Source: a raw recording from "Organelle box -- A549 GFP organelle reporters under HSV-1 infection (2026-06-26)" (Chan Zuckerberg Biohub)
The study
Live A549 human lung adenocarcinoma cells, each well carrying one GFP-tagged organelle marker, are left uninfected or given mCherry-tagged herpes simplex virus 1 (HSV-1) at MOI 3 and imaged by spinning-disk confocal.

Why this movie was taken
It is one of 32 infected fields with this marker (wells B5, C5), alongside 9 uninfected fields (well A5), collected to follow organelle reporters during infection. Nobody chose it for what it shows. Four panels of one field: top left, GFP-tagged G3BP1 (a marker for stress granules), maximum projection that may not span the cells' whole depth; top right, label-free phase reconstructed from brightfield, one plane; bottom left, the virus's mCherry, described as filling infected cells, one plane; bottom right, Hoechst (DNA), one plane. Seven frames at 0, 3, 6, 9, 12, 15 and 18 h after virus was added; 0.352 µm per pixel. Fluorescence is reduced in size, at fixed contrast with gamma 0.7, and the brightest parts can saturate. Bleaching, drift and focus are uncorrected. Cells can move, divide or detach unseen between frames. Fields of one well may overlap and are not independent replicates.

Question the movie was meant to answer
Do G3BP1 distribution, viral mCherry, DNA staining and cell shape change over 18 h after virus is added, and if so when and in which cells?

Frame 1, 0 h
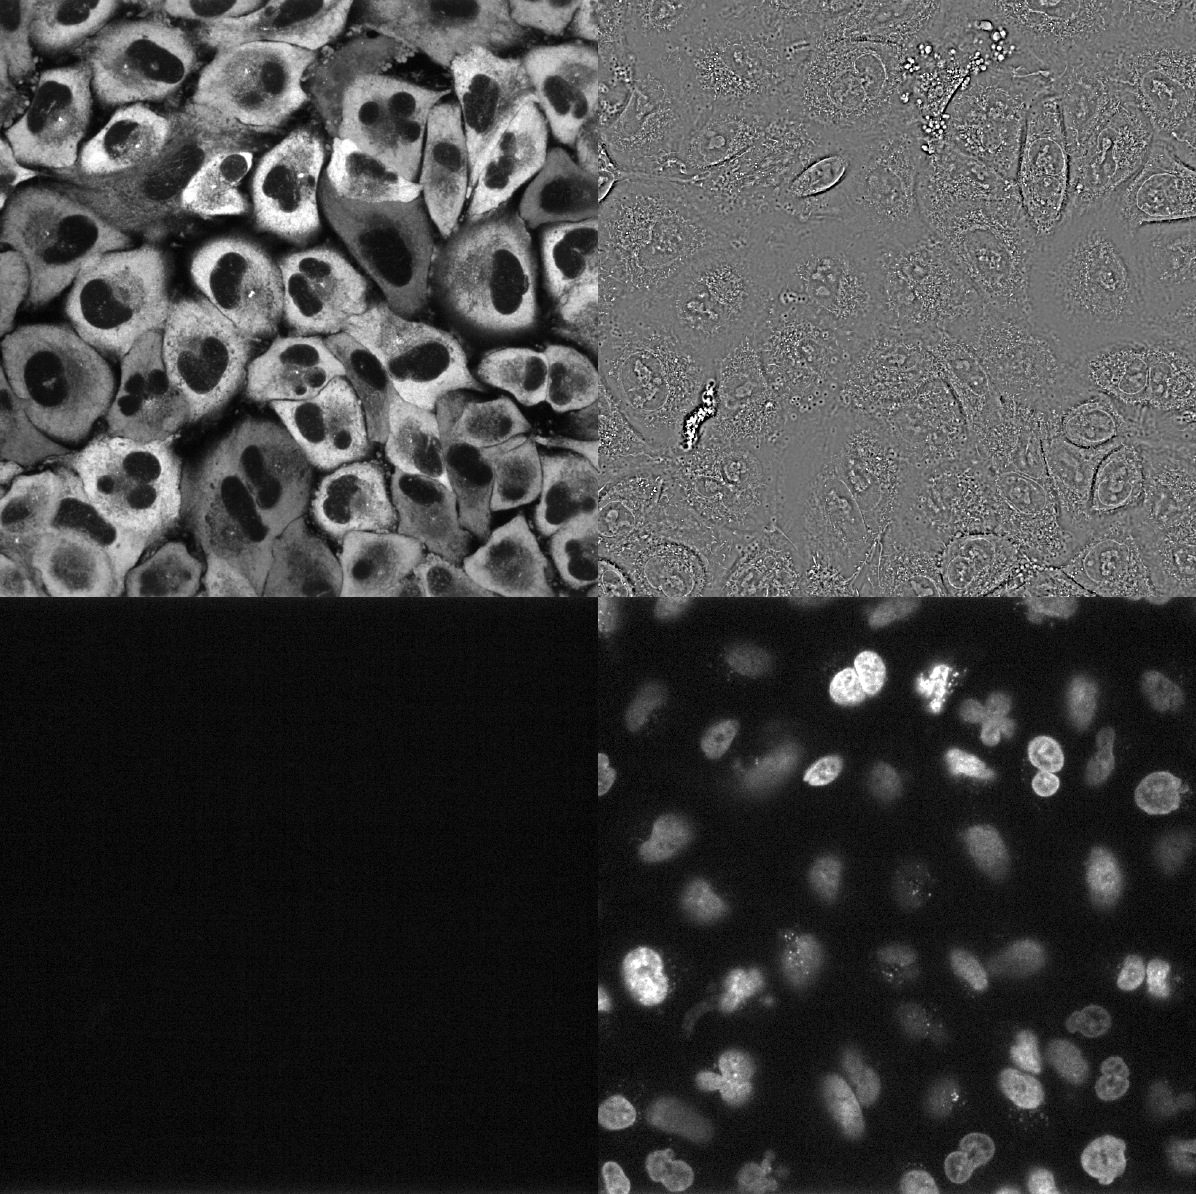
These A549 lung carcinoma cells form a nearly confluent epithelial sheet, and the experiment asks how their translation-stress machinery fares as HSV-1 takes over. G3BP1 is an RNA-binding protein that normally stays dispersed in the cytosol. When eIF2α phosphorylation (for example by PKR sensing double-stranded RNA) stalls initiation, it binds the released mRNA and condenses into stress granules. In other work HSV-1 counters this by several routes: ICP34.5 promotes eIF2α dephosphorylation, Us11 blocks PKR, and vhs degrades mRNA. So granules may be absent, transient or confined to some cells. At MOI 3, random delivery would give about 95% of cells at least one infectious unit, though not in synchrony.

At present the cells look unstressed by this marker: G3BP1 is diffuse through the cytoplasm and excluded from nuclei, at levels that differ between cells. A few cells hold one or two small bright foci, too sparse to call a stress-granule response. No viral mCherry is detectable, as expected before viral gene expression. The cells are spread and in contact, but many have lobed or multiple nuclei, probably from earlier failed divisions. That abnormality predates infection, as does the clump of granular debris with condensed DNA, so neither should later be credited to the virus.

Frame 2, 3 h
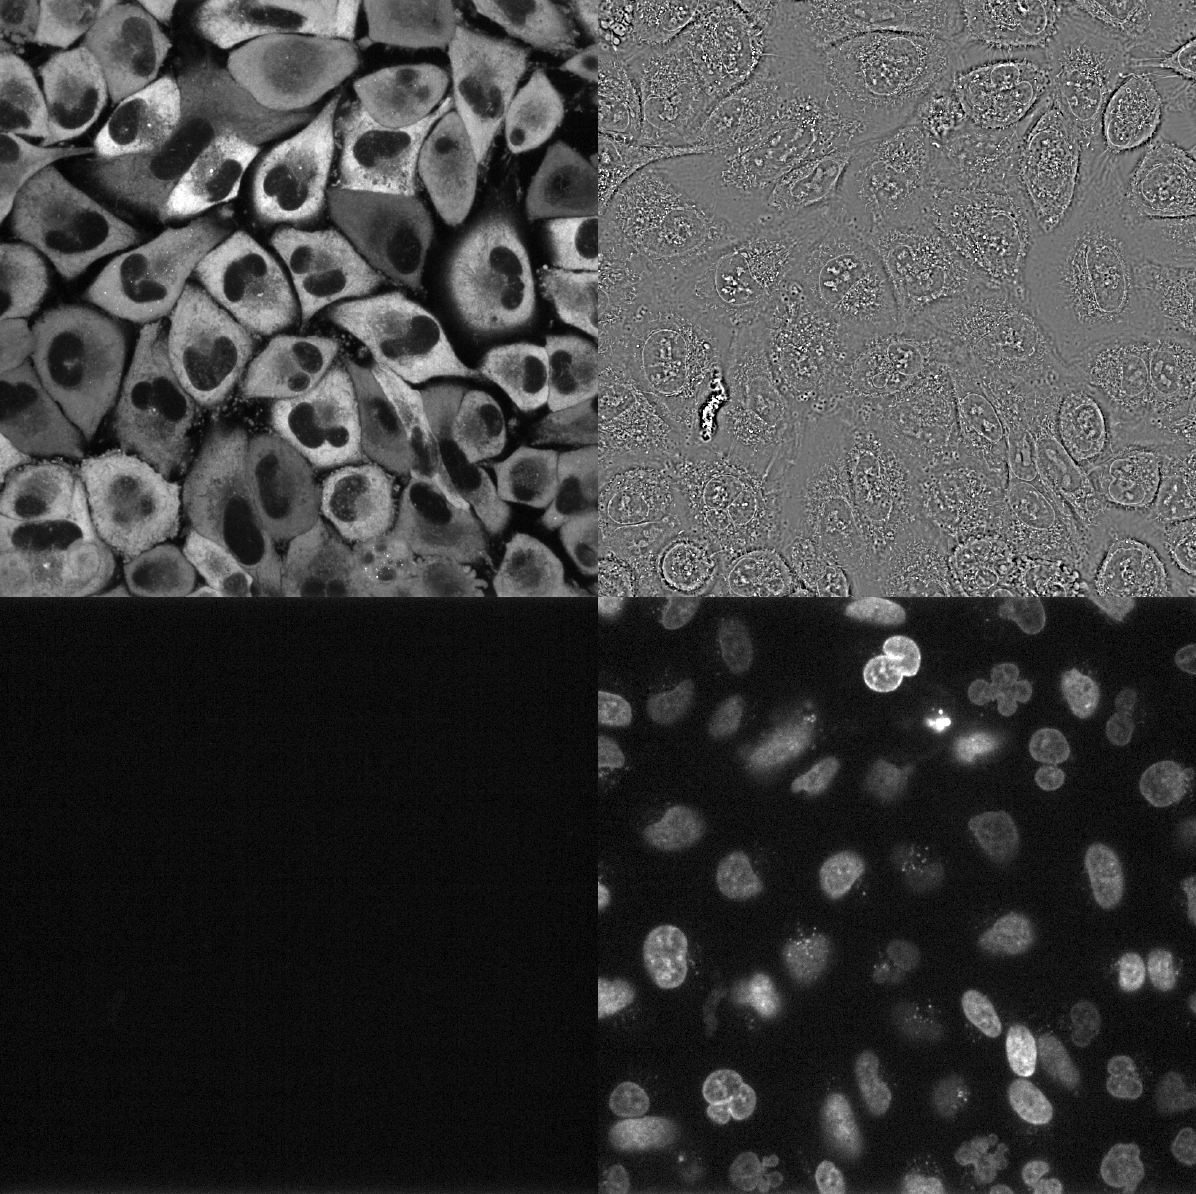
The cells still show no broad stress-granule response at 3 h: G3BP1 remains diffuse in nearly all of them. One cell left of centre now has a few scattered pinpoint foci, and a cell with many small nuclei near the lower edge has a cluster of them between its nuclei. These could be small, early granules, but similar foci existed at 0 h, so they cannot be tied to the virus.

Viral mCherry is still undetectable. This does not mean entry failed: in other work immediate-early transcription is under way by now, and a fluorescent product also needs time to accumulate and mature.

The sheet has loosened somewhat. Several cells have drawn in to angular outlines, widening gaps between neighbours, and the trinucleate cell at lower left has rounded, with a scalloped edge. Early cytoskeletal effects of infection, ordinary motility or handling could each explain this. Hoechst shows no consistent nuclear change; its differences are partly focal.

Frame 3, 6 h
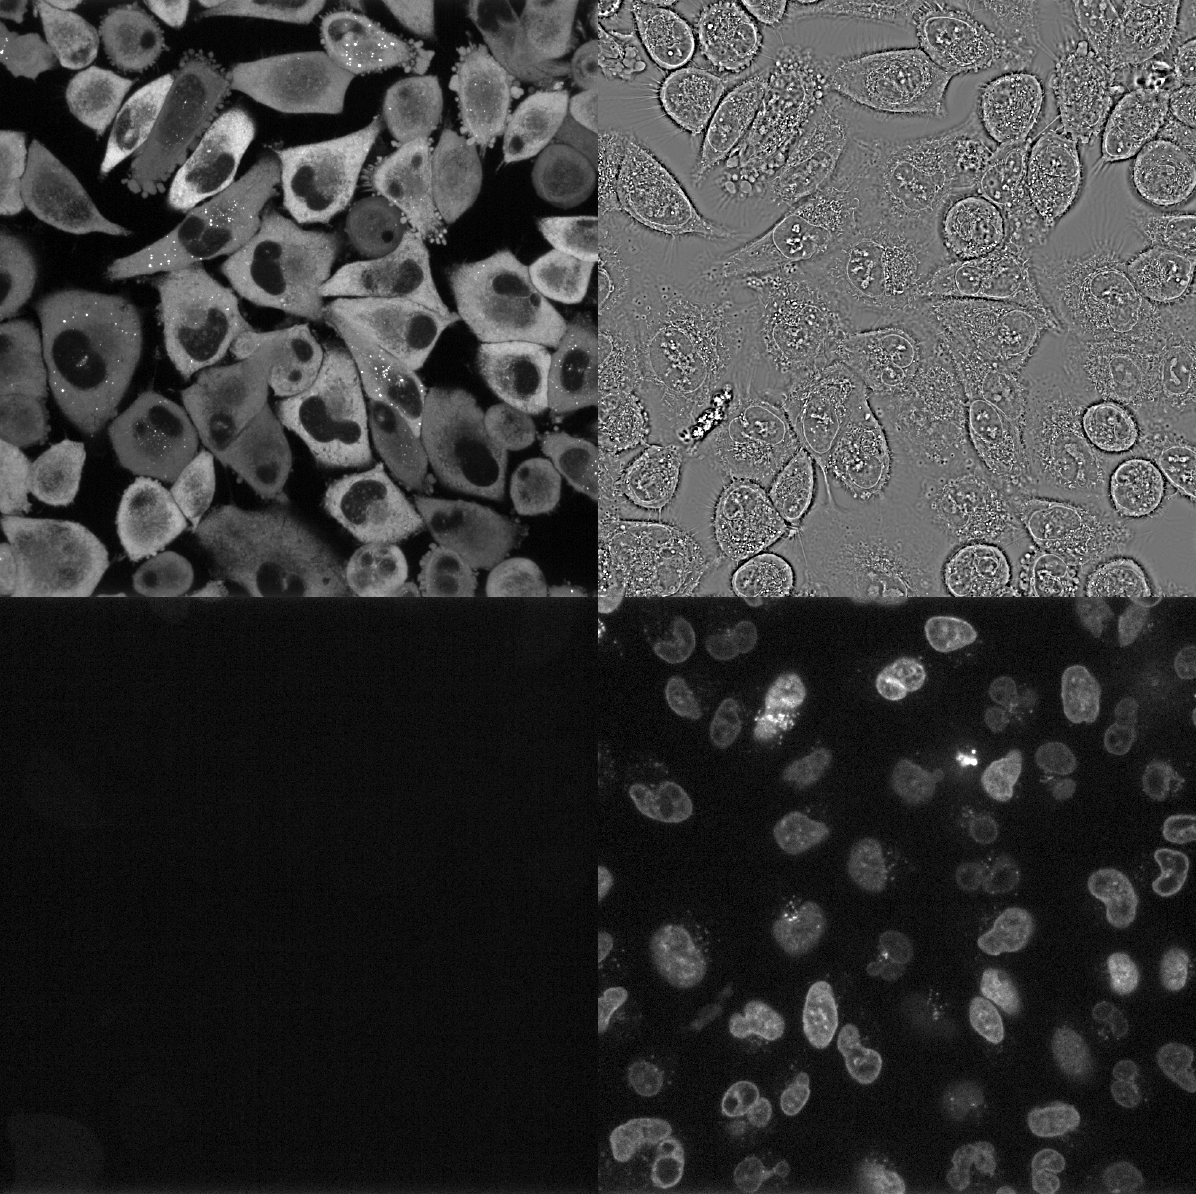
Infection is probably now taking hold: the first viral mCherry appears, barely above background, in a few cells, most clearly the large multinucleate cell in the lower left corner and an angular cell near the left edge. Expression is unsynchronised, as expected when entry and gene expression vary between cells.

A minority of cells have condensed G3BP1 into multiple cytoplasmic foci, including an elongated cell left of centre, the large cell at left, a cell at the top and a narrow one near the middle. These may be stress granules, with initiation stalled, but in A549 cells double-stranded RNA can instead produce small RNase L-dependent G3BP1 bodies that need no eIF2α phosphorylation (PMC7008361). The two clearest mCherry-positive cells keep G3BP1 diffuse, while the granule-bearing cells show no clear mCherry. Viral suppression could explain this, but granule cells could be earlier-stage, abortively infected or uninfected.

Many cells have retracted or rounded, some with bleb-like edges, and this extends beyond detectable mCherry. Uninfected sheets were still spreading at this time, so weakened adhesion is probably infection-related. Chromatin margination has probably begun: about 7 of 46 measured nuclei, including the angular cell's, have Hoechst rims around darker interiors, a pattern absent from the two uninfected fields measured.

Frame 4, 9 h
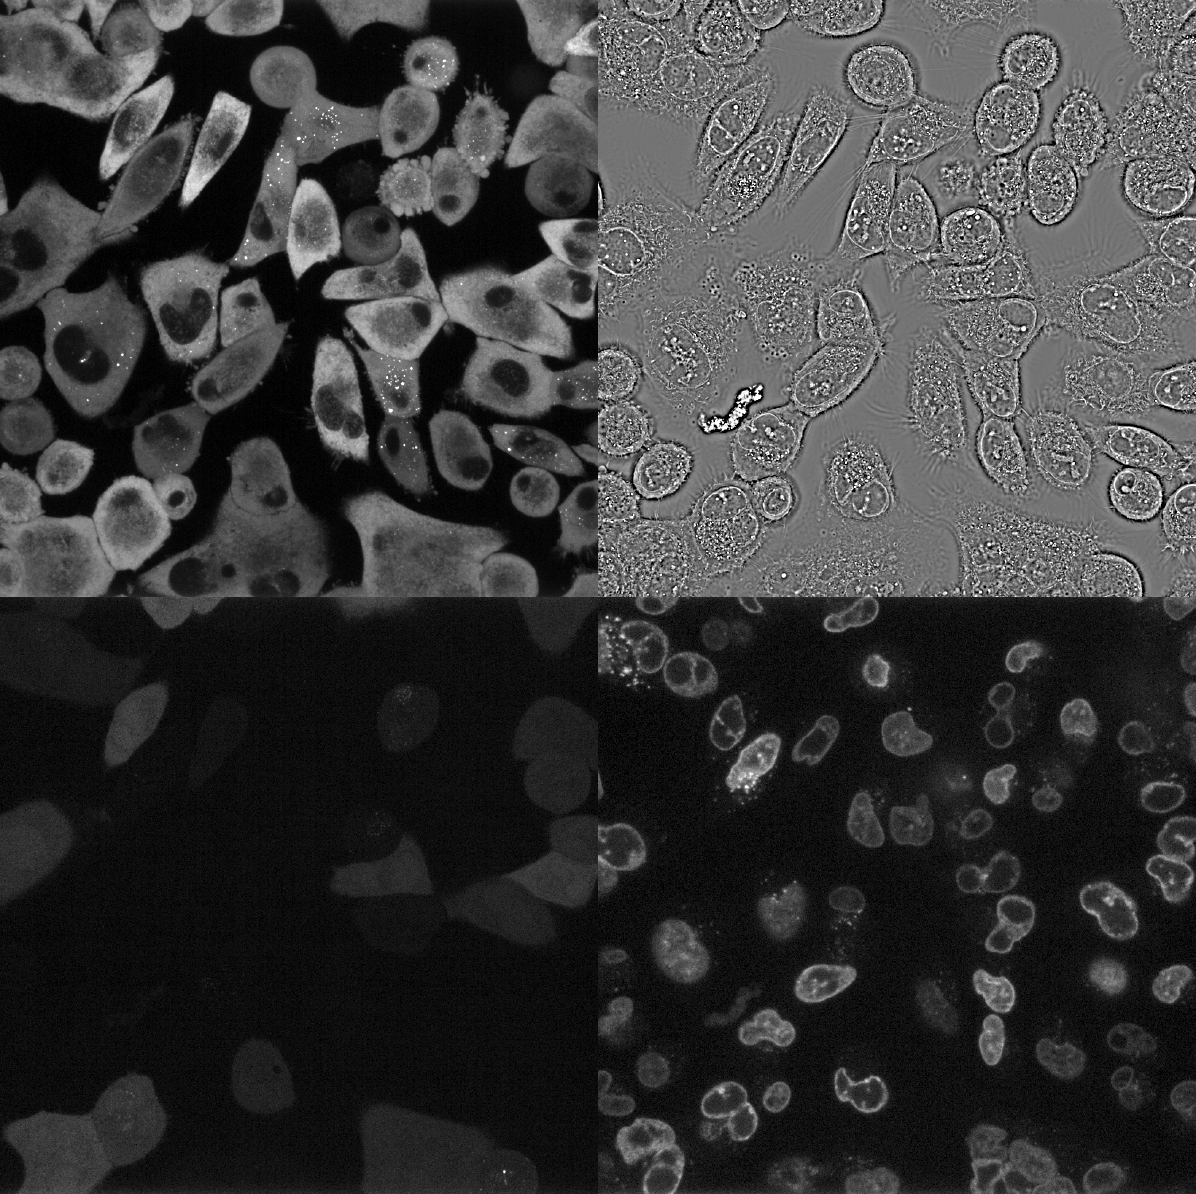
Viral gene expression has spread through much of the sheet: more than a dozen cells now contain mCherry, at very different levels, against a few barely positive cells at 6 h. The cell in the lower left corner, already positive then, is among the brightest.

The split suggested at 6 h strengthens. Clearly mCherry-positive cells keep G3BP1 mostly diffuse, while the conspicuous granule-bearing cells remain without evident mCherry. The narrow cell near the middle and the large cell at left both still have foci, so their stress state either lasts or recurs. Viral suppression of granules could explain this, but so could an antiviral translation block that delays mCherry, or no infection at all.

Host chromatin is now displaced to the nuclear edge in most expressing cells: 12 of 14 measured mCherry-positive nuclei have Hoechst rims around dark interiors, against 8 of 26 without clear mCherry, whereas several granule-bearing cells have evenly filled nuclei. Uninfected nuclei do not show this, so focus alone is an unlikely cause. In other work such margination accompanies the growth of viral replication compartments (PMC6832731); the rimmed, mCherry-negative nuclei may be infected but not yet making enough reporter.

Retraction continues unevenly: many cells are narrow, rounded or blebbed, while some large ones stay spread.

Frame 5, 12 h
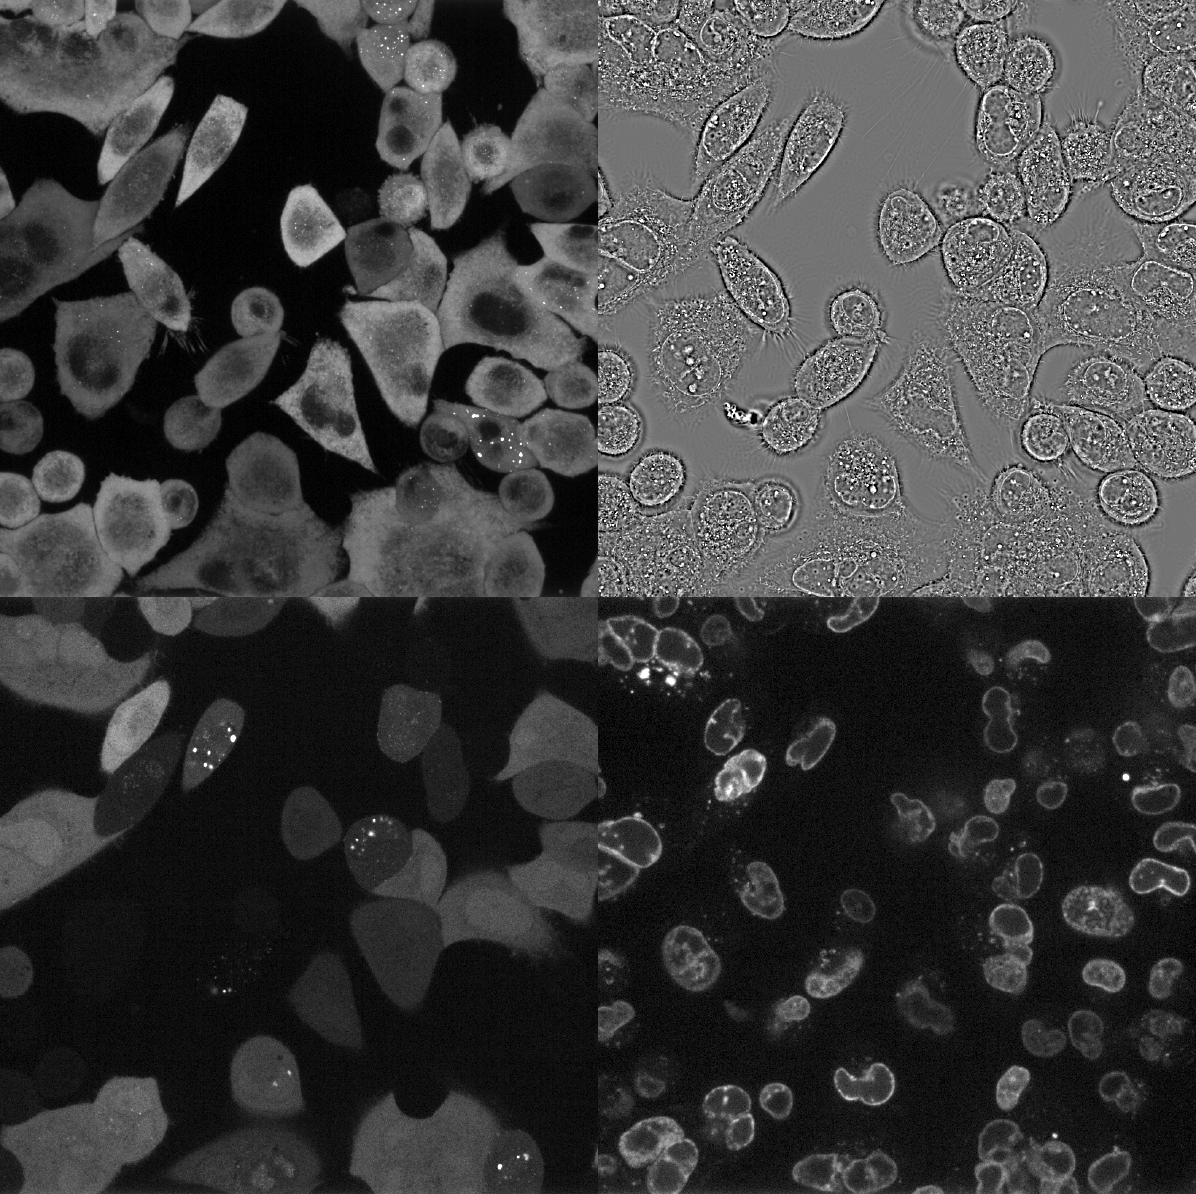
Viral gene expression is now widespread and stronger: mCherry has brightened in cells already positive at 9 h, including those at the left edge and lower left, and has appeared in many new ones. The tagged product is also concentrating in nuclei: it is brighter there than in the surrounding cytoplasm in the left-edge cell, the large upper-left cell and a broad cell right of the middle, and forms nuclear patches in the bottom-centre cell. Several cells hold bright mCherry puncta, notably a narrow cell at upper left and a round one near the middle. G3BP1 shows no matching bright granules there, so these are probably viral-product accumulations, aggregates or vesicles rather than stress granules.

The split persists, with fewer granule-bearing cells than at 6 h: the cell with the largest G3BP1 granules, at lower right, lacks evident mCherry, while strongly positive cells stay mostly diffuse. The large cell at left has lost most of its foci, with mCherry at best marginal, so granules can dissolve without strong reporter expression. Other granule-bearing cells from 9 h cannot be followed confidently.

Most positive nuclei have Hoechst rims around dark interiors, consistent with expanding replication compartments. Rounding is not one-way: a triangular cell near the middle has spread, and some blebbed edges have smoothed.

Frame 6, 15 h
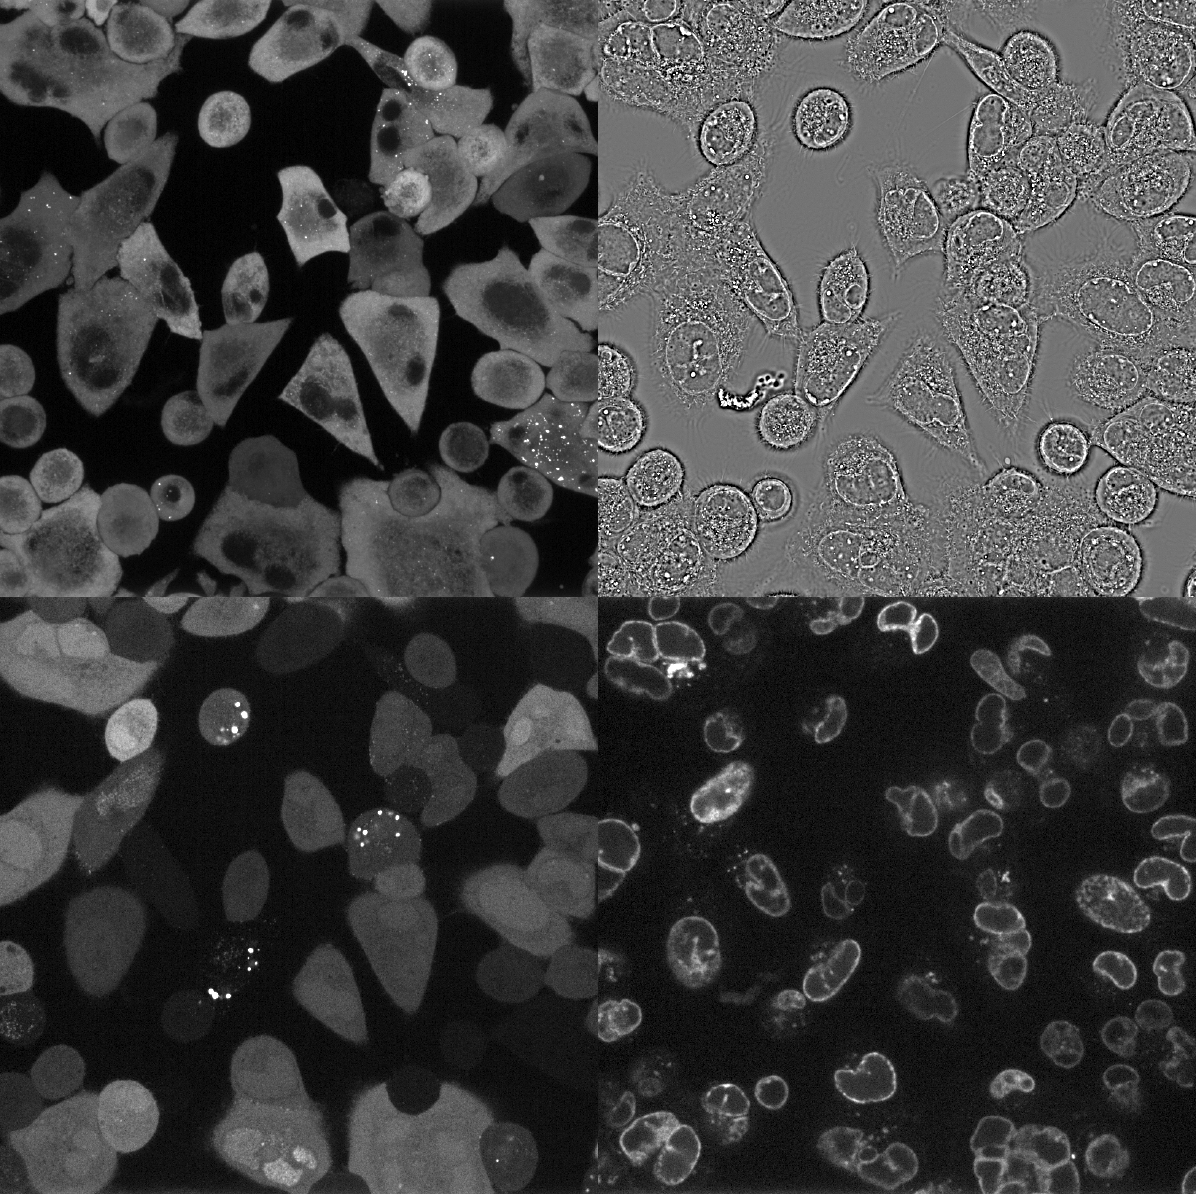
Infection keeps spreading into cells that lagged, and the large cell at left supplies a useful sequence: it held G3BP1 foci at 9 h, had lost most by 12 h, and is now clearly mCherry-positive with only fine specks. That fits a translation block preceding strong viral expression, at least in this cell. The neighbouring narrow cell keeps some foci with very faint mCherry.

The granule/mCherry split now looks less strict. The mCherry-bright cell at the left edge and the compact cell above the middle have gained small foci, so viral control of condensation is probably incomplete, although the foci need not all be stress granules. The most granular area, at lower right, has expanded with many foci and little mCherry; one cell spreading or contact with its neighbour could explain this.

Nuclear accumulation of the tagged product, already visible at 12 h, has strengthened: it stands out in the nuclei of the large upper-left cell, and the patches in the bottom-centre cell have brightened sharply. Shape remains bidirectional: two spindle cells at upper left, one with strong diffuse mCherry and one with bright puncta, have rounded, while several central cells have spread.

